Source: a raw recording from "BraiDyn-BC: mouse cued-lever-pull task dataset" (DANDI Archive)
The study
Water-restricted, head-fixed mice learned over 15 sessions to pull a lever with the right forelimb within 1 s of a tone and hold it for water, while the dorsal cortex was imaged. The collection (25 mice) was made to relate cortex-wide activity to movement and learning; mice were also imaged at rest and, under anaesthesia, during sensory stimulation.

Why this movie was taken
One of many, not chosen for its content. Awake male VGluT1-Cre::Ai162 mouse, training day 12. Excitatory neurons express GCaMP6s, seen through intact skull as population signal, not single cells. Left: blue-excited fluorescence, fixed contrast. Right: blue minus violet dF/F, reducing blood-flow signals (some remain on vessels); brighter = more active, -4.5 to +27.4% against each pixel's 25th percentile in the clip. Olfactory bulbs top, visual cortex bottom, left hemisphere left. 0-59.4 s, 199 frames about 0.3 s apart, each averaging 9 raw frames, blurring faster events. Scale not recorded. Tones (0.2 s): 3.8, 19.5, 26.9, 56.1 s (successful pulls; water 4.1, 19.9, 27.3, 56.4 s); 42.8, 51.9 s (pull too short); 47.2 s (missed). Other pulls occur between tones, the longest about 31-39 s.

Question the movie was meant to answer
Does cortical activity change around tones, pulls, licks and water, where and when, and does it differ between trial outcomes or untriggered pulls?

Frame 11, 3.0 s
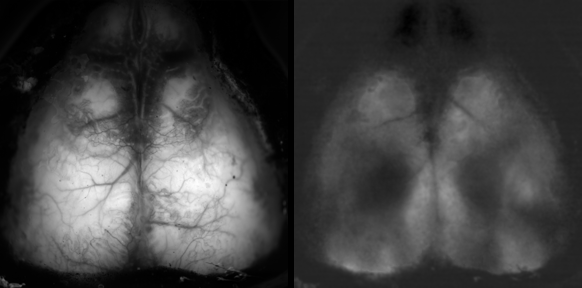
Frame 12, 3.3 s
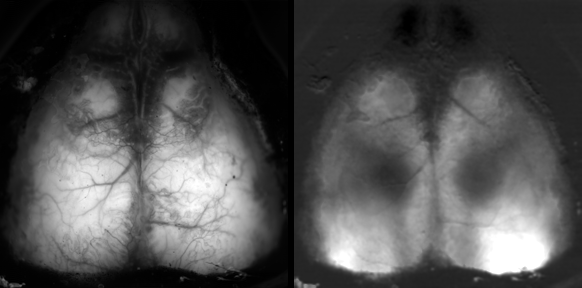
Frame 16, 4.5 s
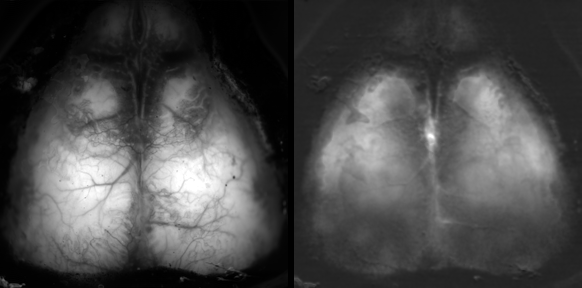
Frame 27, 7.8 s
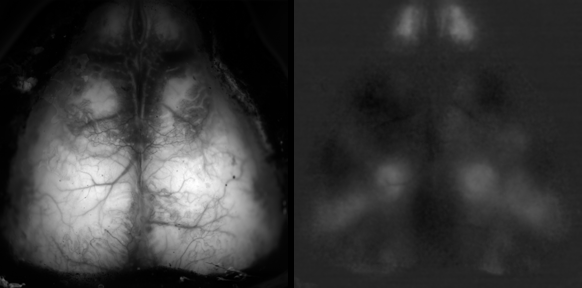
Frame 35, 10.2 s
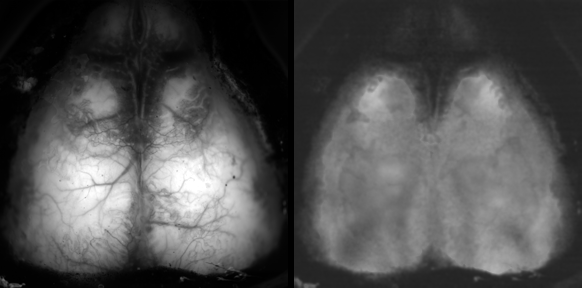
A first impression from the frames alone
A visual or midline surge with quiet medial somatosensory cortex often comes shortly before or at a pull, whether or not a tone sounded. Seen in the frames: the visual/retrosplenial state, often with dark medial somatosensory patches, appears at 3.0-3.3, 9.9, 15.0, 18.6, 31.5, 36.6, 41.1-41.4 and 50.7 s. Recorded pulls begin at 4.0, 9.9, 15.4, 19.7, 31.4, 37.4, 42.8 and 52.2 s, so most follow within about 1.5 s or coincide. The group includes triggered and untriggered pulls. The surge at 48.6 s after the missed tone had no pull, and pulls at 13.4 and 27.1 s had no close surge, so the link is loose. Inference: the state could be an arousal or orienting state in which pulling becomes likely, or a pre-movement eye or face movement. Surges are frequent, so chance alignment is a serious alternative. The notes treat the surges as unrelated to pulling.

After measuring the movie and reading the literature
Visual-midline surges barely, if at all, foretell pulls
Bright visual and midline cortex beside dark medial somatosensory cortex recurs when these mice pause; most of its apparent lead over lever pulls comes from the quiet pause itself, and one-minute clips cannot settle whether a weak extra link remains.

What could not be tested comes first: pupil, face and eye records, 30 Hz timing and whole sessions were not available, so the cause of the surges is open. In this one-minute clip the link to pulls is not above chance.

The cortical state is real. Visual, retrosplenial and medial frontal cortex of both hemispheres brighten while medial somatosensory (limb and trunk) patches stay dark. Raw visual fluorescence rises up to 21% with almost no somatosensory change and a residual image shift of at most 0.04 pixel. Five of five other movies show the layout, one weakly.

The coincidences were selected. Of 15 objectively scored peaks, 9 had a pull nearby, against 46% by chance (p = 0.14), and 10 of 16 pulls had a peak nearby (p = 0.095). Three of the four largest peaks had no pull within 1.5 s. Only 4 of 16 pulls followed a strong visual peak, so 'often' is too strong.

Across four task movies from three mice and 51 isolated pulls, a pull is preceded by unusually quiet somatosensory cortex, average visual cortex and below-average midline cortex. Subtracting the quiet area produces an apparent surge, before toned (17) and untoned (34) pulls alike. Somatosensory activity jumps at each pull and then fades, and the score climbs as a pause lengthens even with no pull coming; it falls with body movement in six of six movies. Tones in this task come after an interval that pulling extends, so toned pulls follow stillness. Comparing frames before a pull with equally late quiet frames leaves no significant excess in any of four movies. Pooled, that test would have caught a 1 SD surge before half of pulls about 79% of the time; in this clip alone, only 36%.

One result goes the other way. Counting strong visual peaks during stillness, 16 of 27 were followed by a pull within 1.5 s, against 12.0 expected for pauses of that length (p = 0.046). In this clip it was 5 of 8 against 3.1 (p = 0.11). The excess fades at a higher threshold and is uncorrected for many tests, but it leans one way. Two movies also hint at a late visual rise. A weak link therefore remains possible.

The nearest published work, PMC9671502, reports less movement and motor-cortex inhibition before self-initiated pulls, with visual cortex least informative. The source paper relates visual and retrosplenial activity to pupil dilation and probably plots average pull-aligned maps, unseen here. Quiet before pulls is thus known. What stays untested is whether brief visual events in stillness add any prediction, and what eye, face or arousal change drives them.

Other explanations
1. Arousal or orienting state that makes pulls more likely (first reader): about 15%. For: a check excess, other3/other4 late visual rise, composite raised before toned and untoned pulls. Against: matched averages null in 4 of 4 task movies; visual average not raised in main and significantly low in other2; only 15 of 63 pulls follow a strong visual peak.
2. Pre-movement face, whisker or eye movement: could cause the visual peaks under either view; untested. The paper says nose and forepaws began moving before lever-pull onset in its example session.
3. Pure chance: adequate for main (p = 0.095-0.14), not for the composite across movies, which quiet medSS carries.
4. Motion or display artefact: rejected for the state. Residual haemodynamics cannot be wholly excluded but fit brief broad bilateral peaks poorly (inference).
5. Tone-evoked response: rejected as a general cause, since most peaks have no preceding tone.

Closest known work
Nearest: PMC9671502 (opened in passages). Self-initiated lever pulls, wide-field calcium imaging: body movement decreases and motor cortex is inhibited before pulls; limb somatosensory cortex is most informative, visual least. Same: quiet somatomotor cortex before pulls, little visual lead. Differs: uncued task, predictions seconds ahead, 15 s pull-free controls. Left as new: only the specific spatial pattern next to pulls in this task, and an unproven weak visual link.
PMC7758730 (opened in passages): in enforced quiescence, baseline fluorescence is slightly lower and low-frequency power lower before engaged trials; wheel task.
PMC12871110 (opened in passages): spontaneous motifs confined to retrosplenial or visual cortex; parietal-retrosplenial motif weakly correlated with movement at -1 s; mutant-mouse study.
PMC11136495 (opened in passages): whisking without walking, with raised pupil, aligns with retrosplenial and secondary visual ensembles; two-photon.
PMC12307678 (opened): source paper, pupil-like VISp and RSPagl.
PMC10120783 (not opened; abstract): cortical networks at starting and stopping locomotion.

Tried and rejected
Separate traces and composite; three prominence settings; 0.6 and 1.5 s windows; matched horizons 0.6, 0.9, 1.5 s, none significant in main or pooled; regions jittered 5 px, matched composite stays 0.00 to 0.08 pooled and -0.32 to -0.26 in main; peak tests over three signals, thresholds and windows. Results that favoured the finding: composite peaks followed by pulls in other2 (p = 0.004) and other3 (p = 0.014), not visual+midline alone (p = 0.24, 0.23); main composite p = 0.033 and toned p = 0.005; a check excess. No multiple-comparison correction. My first draft said untoned pulls show no effect; that holds for 5 pulls in main, not for 34 pooled.
Not run, because unavailable: pupil, face, 30 Hz and full-session tests.
Could processing create it? Averaging 9 frames cannot make the spatial pattern but hides order within 0.3 s, so 'at' and 'before' blur. Slow GCaMP6s decay lengthens the medSS tail and the composite's recovery (inference). The per-clip baseline and subtraction of medSS make the composite rise when medSS is merely quiet. A 60 s excerpt of a 30 min session limits counts. The brain-wide shared signal is large in other2, other5 and other6, so the state is a departure from it, not true anticorrelation.

